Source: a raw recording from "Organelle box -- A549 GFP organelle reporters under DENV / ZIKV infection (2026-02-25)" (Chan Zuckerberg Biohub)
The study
Live A549 human lung adenocarcinoma cells, each well carrying one GFP-tagged organelle marker, were imaged in 3D every 6 h on a spinning-disk confocal: two uninfected replicate wells, one with Dengue virus and one with Zika virus per marker. The collection lets organelle reporters be compared with and without infection.

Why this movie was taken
It is one field of uninfected control well B4, one of 17 uninfected fields (wells A4, B4) with this marker; Dengue and Zika have 9 each. No virus was added. Left: GFP-tagged ATP1B3, a plasma membrane marker, as a maximum projection that may not span the whole cell depth (gamma 0.7; brightest parts can saturate). Right: label-free phase reconstructed from brightfield, one plane, same field. There is no nuclear or infection channel. Four frames, at 0, 6, 12 and 18 h after the first; filming began a few hours after virus was added to the infected wells. 0.352 µm per pixel. Cells can move, divide or detach unseen between frames; bleaching, drift and focus are uncorrected. The field was not chosen for an event and may be uneventful; fields of one well may overlap.

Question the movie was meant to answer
Without virus, do the number, shape and arrangement of the cells, and the distribution and brightness of GFP-ATP1B3, change over 18 h, and if so how?

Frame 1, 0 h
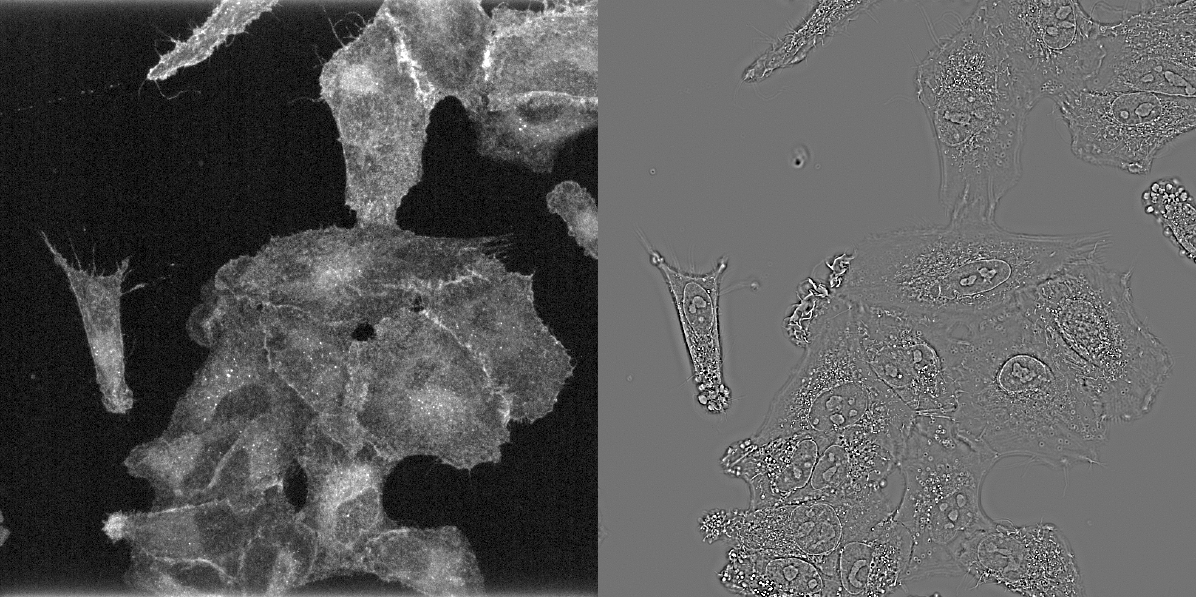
These A549 cells, an epithelial line from a lung adenocarcinoma, carry GFP on ATP1B3, the β3 subunit of the Na⁺/K⁺-ATPase. In other work, β subunits help the catalytic α subunit fold and reach the surface, where the pump exports three Na⁺ and imports two K⁺ per ATP, sustaining ion gradients and cell volume. The marker therefore outlines the plasma membrane and also shows β3 travelling through internal membranes. Without virus, the movie tests how much cell arrangement and marker distribution change through ordinary growth and movement.

At the start the culture is subconfluent: flat cells form cohesive islands, with a few solitary cells on bare substrate. ATP1B3 covers the cell surfaces and brightens along cell–cell contacts, where two membranes meet and stand edge-on; the projection alone could produce this without local enrichment. Puncta in several cells are probably endosomes or other trafficking vesicles, while the central glow may reflect thicker cell bodies or pump still in the ER and Golgi.

The solitary elongated cell bears thin spikes at its broad end, either filopodia or retraction fibres, and dotted membrane traces on open substrate suggest earlier migration. Phase shows intact nuclei with nucleoli and no obvious mitotic figure, so the clearly visible cells appear to be in interphase.

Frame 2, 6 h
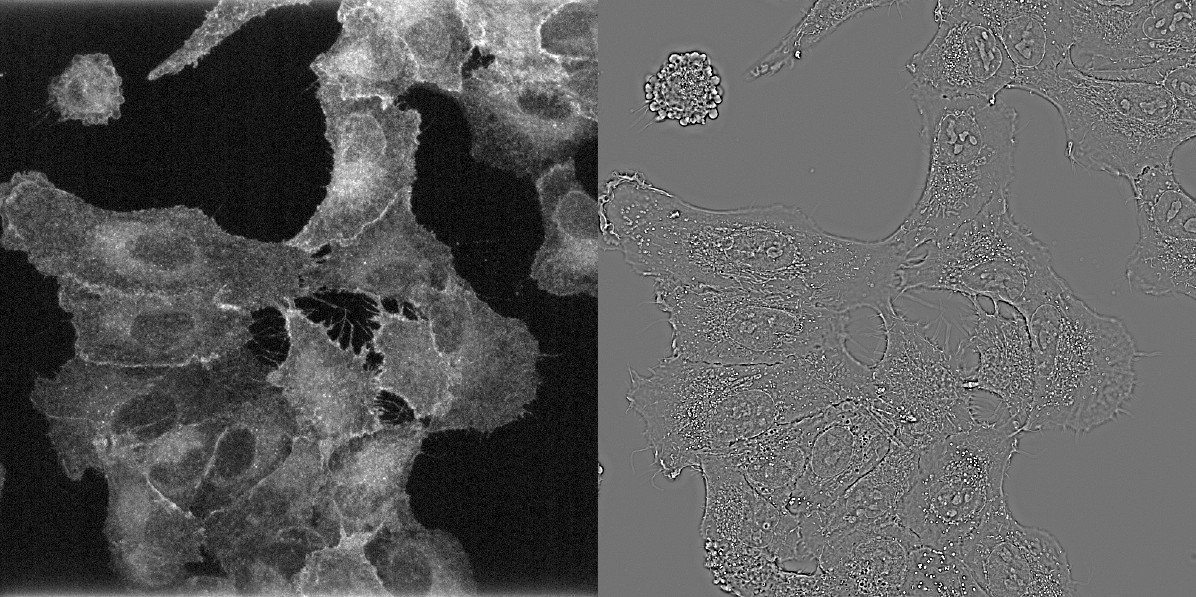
The island is spreading on its outer side while its interior opens: cells now occupy substrate that was bare beside the island at 0 h, and cell cover of the field rises from about 55 to 64%, yet gaps have appeared among the central cells. Thin, partly branched ATP1B3-positive strands cross these gaps, most likely retraction fibres left where membrane withdrew from adhesions. The broad central cell's place is now taken by two smaller, brighter cells with gaps between them. Where they still touch, phase shows a short dense bar, about 5 µm long, that could be a midbody, the remnant of cytokinesis. They are therefore probably sisters from an unseen division, now respreading, though contraction and neighbour exchange could also explain them.

The solitary elongated cell has left its position, and either joined the island or moved away. A compact cell with a heavily blebbed margin now sits nearby on open substrate; it could be that cell, a dividing cell or a dying one. Blebbing alone does not mean death: where a heavily blebbed cell stood at the field's edge at 0 h, a spread, smooth-edged cell with an intact nucleus now lies, possibly the same cell.

ATP1B3 still marks surfaces and contacts without a clear overall brightness change. Nuclei stand out more as dark ovals and bright puncta are fewer, consistent with flatter cells or a different sampled depth, so altered trafficking is not established.

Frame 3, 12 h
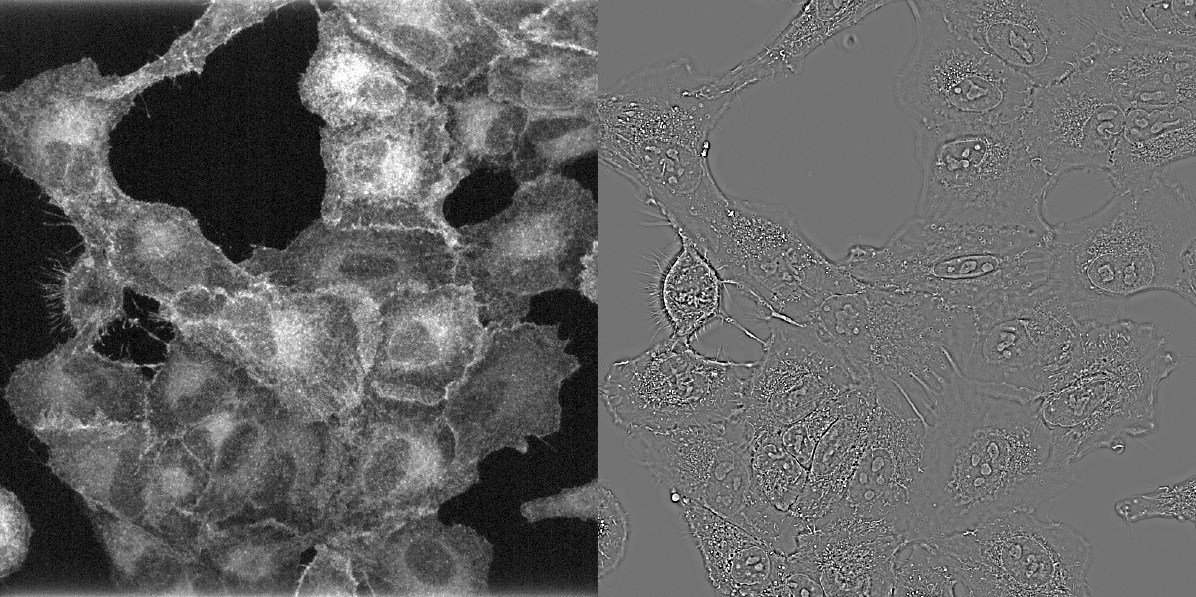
A cell at the island's margin is in mitosis while the sheet around it knits back together. The compact spindle-shaped cell has drawn in its edges, has no visible nuclear envelope or nucleoli, and carries a dense band about 13 µm long across its middle in phase, where ATP1B3 is dimmer; this is most probably a metaphase plate. Its fringe of fine spikes and its tethers are then mitotic retraction fibres: in other cells, mitotic entry dismantles focal adhesions and these fibres keep the shrinking cell anchored (PMC9106588). Deeper in the island, one of two cells that shared a straight ATP1B3-bright contact at 6 h has been replaced by two small nuclei with a new thin contact between them, so it has probably divided too.

The central gaps seen at 6 h have closed, and the broad channel beside them has shrunk to a small oval opening as cells spread and met. The earlier openings were therefore temporary. Broad ATP1B3-bright bands at some new contacts suggest overlapping cell edges, which stack extra membrane in the projection. Near the former blebbed cell's position lies a spread cell joined to an elongated neighbour. If it is the same cell, death becomes unlikely, but its identity is unproven.

ATP1B3 is brighter beside several nuclei and outlines some of them, consistent with β3 in ER or Golgi, though thicker cell bodies or focus could contribute.

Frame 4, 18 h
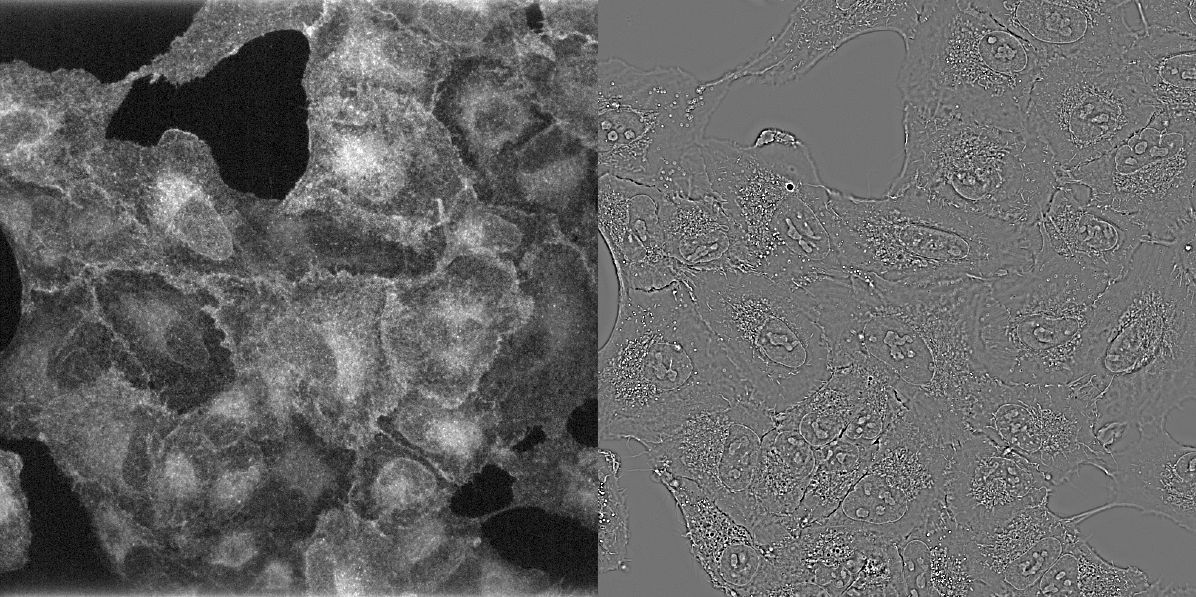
The island is closing into a nearly continuous sheet: cells have covered the fibre-crossed gap and the oval opening, the large bare area has shrunk to about half, and cells now cover nearly 90% of the field. One cell bordering it pushes a rounded lobe onto the free substrate, with an ATP1B3-bright, phase-dense rim that is probably a ruffling edge. Its perinuclear glow lies between nucleus and lobe, as expected if its Golgi faces the direction of movement, though this could be thicker cytoplasm.

The mitotic spindle-shaped cell is gone. Two small, adjacent cells with re-formed nuclei lie about 20 µm from its former place and are probably its daughters, respread within 6 h, although neighbours could have moved in. In the island's interior, the other cell of the pair seen at 6 h has probably divided as well: four small nuclei, parted by thin ATP1B3-positive contacts, now sit where two cells shared one. About 31 nuclei are in view, and these local doublings point to division as a main source, with migration across the field edges also contributing.

Jagged ATP1B3-bright margins beside dimmer cells suggest overlapping edges and cell-to-cell differences in expression or thickness. Over 18 h, arrangement changed far more than the marker, which stayed on surfaces, contacts and perinuclear regions while its mean brightness over cells stayed within about 10% of its average.

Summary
Uninfected A549 cells behave here as a motile, proliferating epithelium that breaks and remakes its contacts while filling free substrate. At 0 h, cohesive islands and a few solitary cells are separated by wide bare areas. By 6 h the main island has spread outward, but its interior has opened, leaving ATP1B3-positive strands, probably retraction fibres, across the gaps; two probable sister cells lie among them. A compact blebbed cell stands alone nearby. By 12 h the central gaps have closed, and the slender cell whose tip was free at 0 and 6 h has met a neighbour. A spiny, contracted cell with a probable metaphase plate sits beside a fibre-crossed gap. By 18 h that gap has closed, two small cells lie near the mitotic cell's place, and the cells form a nearly continuous sheet around the remaining openings.

Throughout, ATP1B3 marks surfaces and contacts, as expected for a Na⁺/K⁺-ATPase subunit at the plasma membrane, with a perinuclear pool that probably includes ER and Golgi; in other work only assembled αβ complexes leave the ER (PMC8192048).

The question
The movie answers much of it. Arrangement clearly changes: cell cover rises from about 55 to 64, 77 and 88% of the field, with temporary internal gaps at 6 h. Shape changes too, through spreading, contraction and respreading. Visible nuclei rise from about 17 to 31. A549 cells in other work divide about every 21 h (PMC4964947), which alone would give about 1.8-fold in 18 h, so division could account for the rise; the mitotic cell at 12 h and the pair of interior cells that became four support this, but movement across the field edges is not excluded. Covered area per visible nucleus hardly changes (roughly 1,400 to 1,250 µm²), so the sheet fills by adding cells more than by flattening each one.

ATP1B3 stays on surfaces and contacts. Mean brightness over cells varies within about 10% of its average without a trend. Bright puncta fall to under half by 18 h, as they also do in three other uninfected fields, so the decline is not peculiar to this field; perinuclear signal is more obvious at 12 and 18 h. Focus, cell thickness or crowding could produce both changes.

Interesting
1. Blebs cluster on several exposed cells early: the solitary cell's narrow end, a cell at the field's edge and island-margin cells at 0 h, and the compact cell at 6 h. They are scarce by 18 h here, but two fields of the other uninfected well still have blebbed cells at 12 h or later, on free edges. Exposure therefore seems a better guess than recovery from plating. Confidence is moderate; imaging every few minutes with a death dye and a myosin inhibitor would help.

2. Dotted ATP1B3-positive trails lie on bare substrate at 0 h. They could be migrasomes or broken retraction fibres, which would mean moving cells shed pump-containing membrane. Confidence is low; test with tetraspanin-4 labelling and frequent imaging.

3. Neighbouring cells differ in ATP1B3 brightness, with jagged bright margins beside dimmer cells at 18 h, and another field of the same well is about 40–45% dimmer throughout. Differences between cells or fields thus exceed any change over time, and small infection effects would be hard to see without many fields. Unequal expression, overlapping edges, thickness or focus could contribute. Full z-stacks with an independent membrane dye, plus endogenous α1 and β3 staining, would separate these.

